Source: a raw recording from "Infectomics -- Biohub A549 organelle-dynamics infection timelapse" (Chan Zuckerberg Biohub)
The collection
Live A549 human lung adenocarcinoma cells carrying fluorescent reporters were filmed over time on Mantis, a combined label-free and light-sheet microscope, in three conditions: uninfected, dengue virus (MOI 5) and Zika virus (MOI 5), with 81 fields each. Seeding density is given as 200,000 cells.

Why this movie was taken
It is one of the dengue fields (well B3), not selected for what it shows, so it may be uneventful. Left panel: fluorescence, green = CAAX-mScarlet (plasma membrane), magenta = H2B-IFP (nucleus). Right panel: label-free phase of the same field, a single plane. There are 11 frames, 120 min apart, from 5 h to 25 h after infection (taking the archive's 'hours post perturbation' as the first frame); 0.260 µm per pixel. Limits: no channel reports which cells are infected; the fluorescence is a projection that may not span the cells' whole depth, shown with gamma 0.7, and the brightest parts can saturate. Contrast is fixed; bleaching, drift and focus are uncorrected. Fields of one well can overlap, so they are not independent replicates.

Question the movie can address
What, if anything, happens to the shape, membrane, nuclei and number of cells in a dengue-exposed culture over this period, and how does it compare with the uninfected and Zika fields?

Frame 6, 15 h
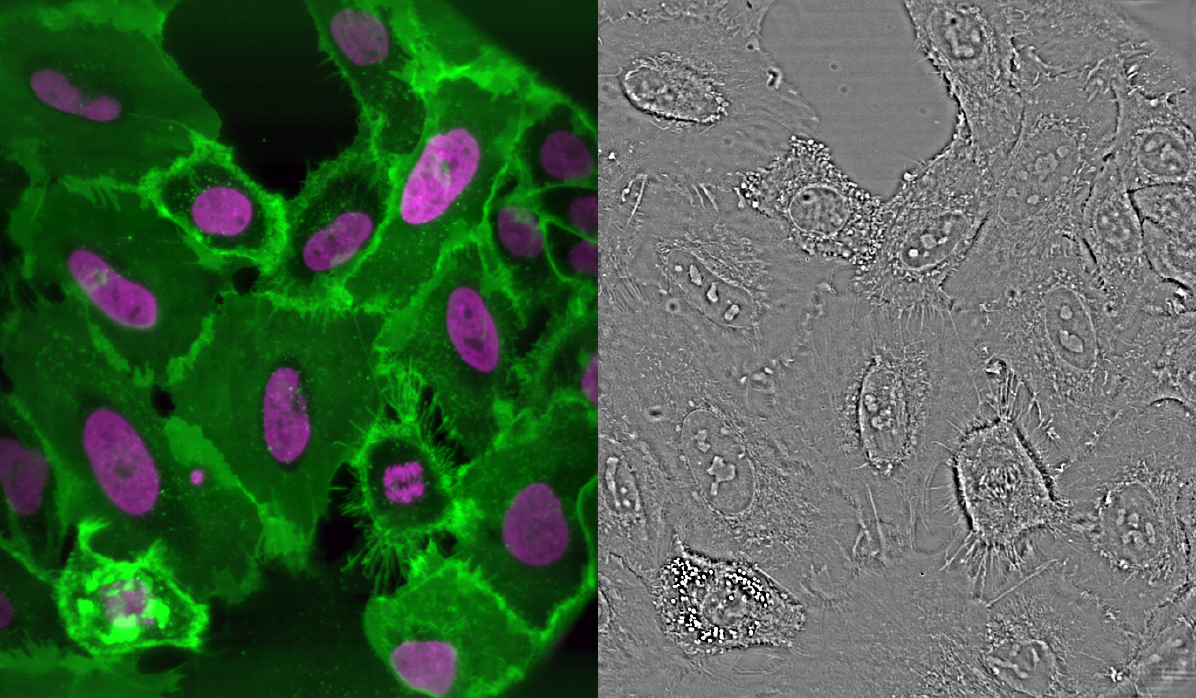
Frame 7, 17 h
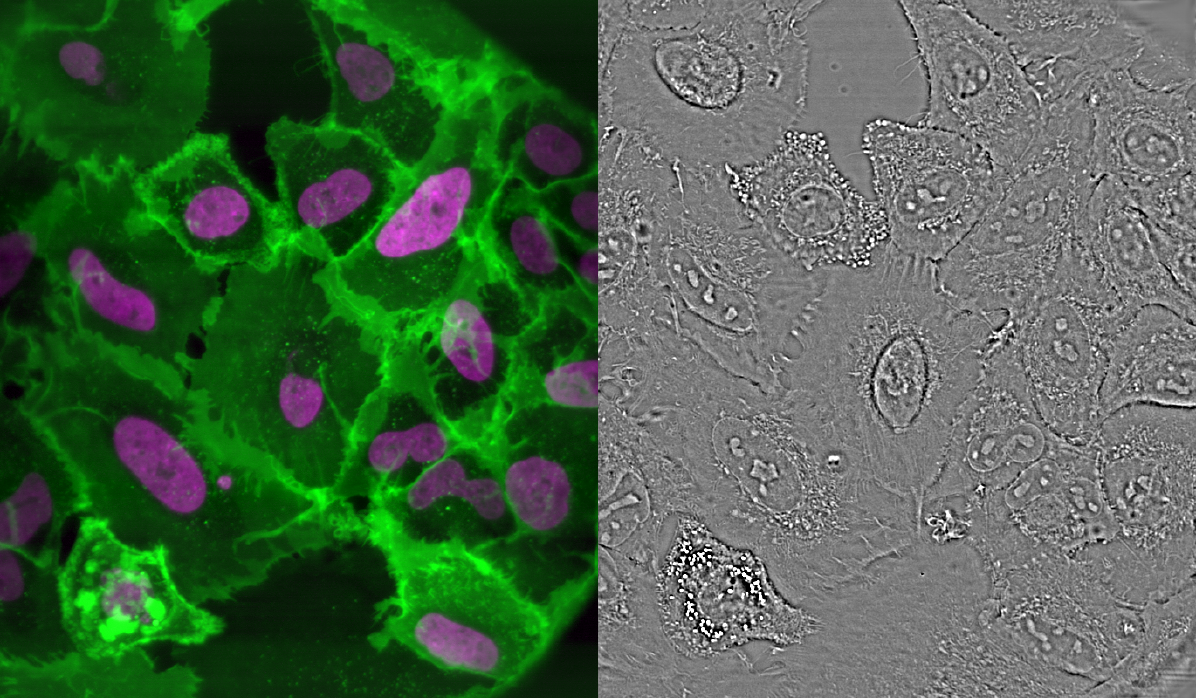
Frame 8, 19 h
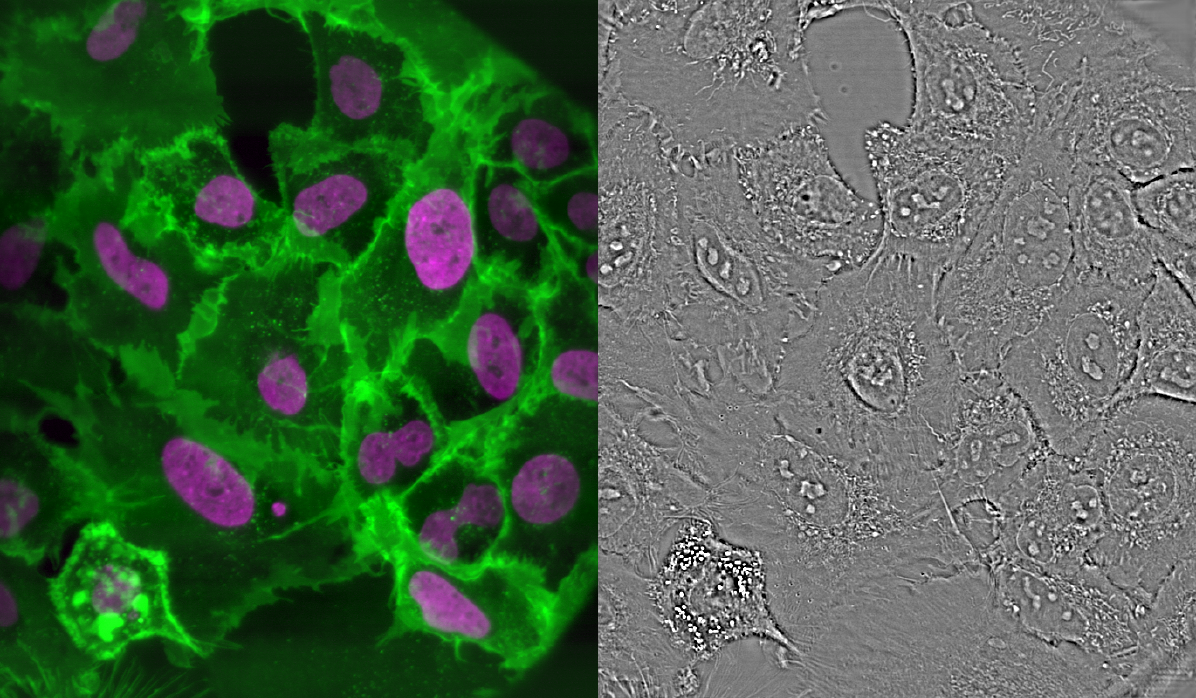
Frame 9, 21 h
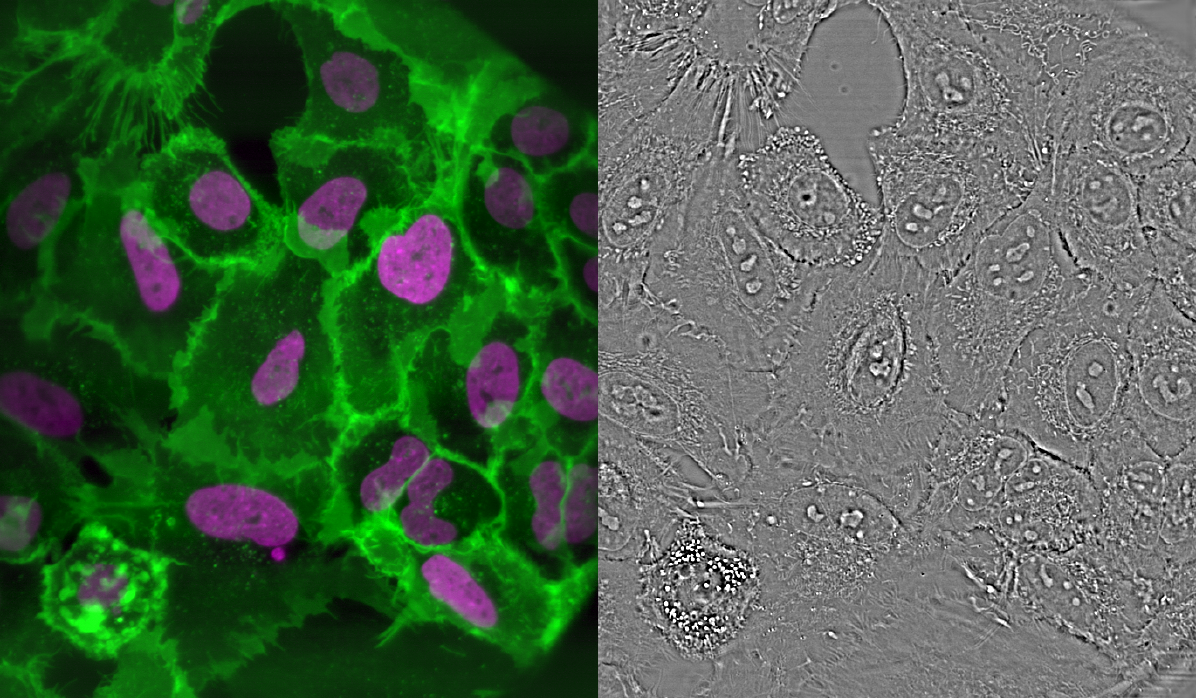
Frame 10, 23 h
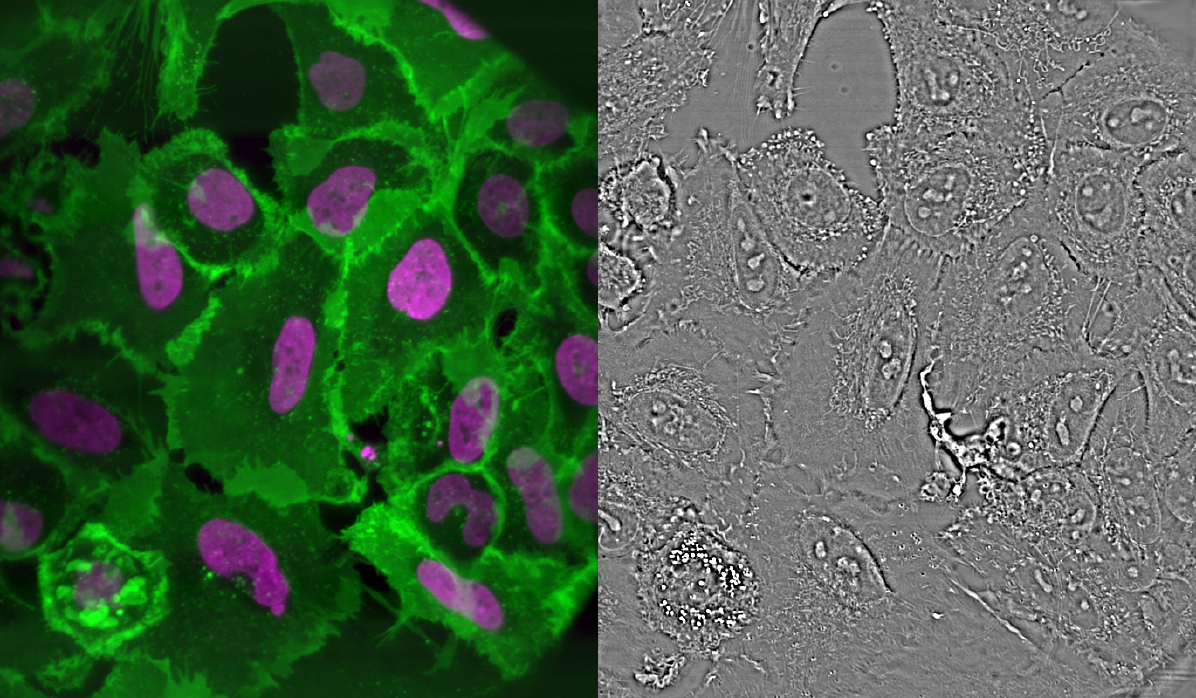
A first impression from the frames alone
Both daughters of one division have deeply indented nuclei for hours, with CAAX puncta in one hollow, and both probably die. Frames: early anaphase at 15 h gives one waisted and one bent nucleus at 17 h. The shapes persist to 21 h instead of rounding up. At 21 h CAAX puncta lie in the hollow of the C-shaped nucleus, within CAAX-poor cytoplasm. The waisted nucleus fragments by 23 h and the C-shaped one is gone by 25 h. Knowledge: lobed nuclei can follow faulty segregation, and flavivirus replication on remodelled perinuclear ER can push on the nucleus. Inference: sister fates may be linked by inheritance, either of a mitotic error or of a growing juxtanuclear compartment that both daughters received. Lobed nuclei also occur in uninfected fields and three smooth-nucleus cells died too, so the link is weak.

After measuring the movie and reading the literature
Two daughter cells with indented nuclei both vanish
In one dengue-exposed field, one dividing cell gave two daughters whose nuclei stayed notched for at least 4 to 6 hours before one died and the other probably died, but whether the shape, the virus or shared ancestry had anything to do with it could not be tested.

The tests that would decide the cause could not be run: nothing marks infected cells, frames are 2 h apart, and this is one pair. What follows is therefore a confirmed sight with an open explanation.

Seen, in 1 sister pair of 1: a smooth nucleus at 13 h (solidity 0.982) is in early anaphase at 15 h, and at 17 h two indented nuclei lie there, about 0.91 and 0.72-0.78; a neighbour is 0.98. Their summed histone signal is about 1.1 times the mother's, compatible with kinship. The waist lasts by eye to 21 h and the C to 23 h. Phase outlines agree, so the projection did not make the notches, though tilt could exaggerate them.

Membrane puncta are denser in the hollow at 19 and 21 h (10.6 v 4.2; 8.4 v 4.3 per 1000 px), not at 23 h (3.2 v 4.1). A cruder test did not show enrichment. One daughter dies by 23 h; the other is probably dead by 25 h, inferred across a 2 h gap.

Not established: any link between sister fates, shape and virus. One uninfected nucleus stayed irregular from 13 to 21 h after division and lived, and one Zika-well crescent lived to the end. Those two show that lasting indentation need not kill within hours. A rough count gives 6 of 20 nuclei lost or rounding in this field by 25 h, smooth ones included, so two sisters lost together is not surprising.

Several results lean the other way. The uninfected example is milder (lowest 0.84) and its sister looked rounder. Its well's cleft cell showed no hollow enrichment, and the Zika hollow was almost free of spots. Debris-like texture and low-solidity fractions were higher in two or three dengue fields than in the uninfected ones, by measures with known faults.

My best guess, about 60%, is ordinary lobing at mitotic exit followed by death unrelated to shape. A shared mitotic fault (known kind) or a viral compartment (nearest opened paper, PMC8699624; mature dengue form at 48 h) each stays near one in six. Linked sister death is known from drug-treated cells. The record has no paper. Only about 6 divisions were viewed in five other movies, so its absence there says little. Marked infection and many sister pairs are needed.

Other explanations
1. Juxtanuclear viral compartment pushing on the nucleus, about 17%. For: Zika compartments make bean-shaped nuclei (PMC8699624); more debris in dengue and Zika fields than uninfected; the most indented nuclei measured are in dengue and Zika wells. Against: mature dengue compartments appeared at 48 h, not 24 h, in that study (SNB19 cells); indentation is there at 17 h in the first frame after division; one uninfected nucleus is also irregular. No infection channel; CAAX puncta do not show virus.
2. Mitotic or nuclear-reassembly fault shared by both daughters, about 18%. For: both abnormal at once; H2B sums differ about 1.2-1.3 fold; lobulation by faulty reassembly is known (PMC4350100). Against: no bridge, lagging chromosome or micronucleus seen, in only one anaphase frame; the inequality is within mask and depth error.
3. Wrong sister pairing, about 5%; separately, the C cell moved or detached rather than died, perhaps 15%. Debris near its last position argues against exit.
4. Shape made by imaging: unlikely. The single-plane phase outlines match the projection at 17-23 h and a projection tends to fill a notch, not make one. A tilted or folded nucleus could exaggerate the C.

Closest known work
Nearest: PMC8699624 (opened, passages): Zika compartment beside a bean-shaped nucleus in fixed SNB19 cells; dengue's similar, mature at 48 h. Differs: cell line, stained virus, no sister tracking; its few mitoses looked normal. Left as new: only one live sister pair, both indented and both lost, cause unknown.
PMC6299096 (opened, passages): sister times to death correlate (about 0.64, 93 pairs, cisplatin, HCT116); no virus or nuclear shape.
PMC4350100 (opened, passages): YB-1 knockdown in HeLa gives lobulated nuclei after faulty reassembly; no virus or death link.
PMC13288479 (opened, passages): West Nile and Zika replication vesicles cluster at the microtubule-organizing centre in A549 cells; clustering delayed death; no dengue result in passages read.
PMC10308086 (opened, passages): nuclei are rounded just after mitosis and deform later; this counts against calling immediate lobing usual, in general terms.
PMC13761373 (abstract only): nuclear blebs form within 12 h of mitosis. PMC7290758 (abstract only): Golgi compact near the centrosome in G1.

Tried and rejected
Global-threshold fractions of nuclei with solidity below 0.93: 0.12 main; 0.28 and 0.29 other dengue; 0.09 and 0.18 uninfected. Two dengue fields exceed both controls, which leans against my reading, but touching nuclei merge and dim ones break up, so it is not a fair test. Hollow-versus-ring spot fraction did not show enrichment in usable masks; the one high value at 21 h (0.43 v 0.18) came from a cut mask (2121 px) and is not used. Masks leaked for other3, other5, main 17 h and most threshold-95 runs. Rough-phase area also responds to focus. Sister concordance and infection: not testable here.

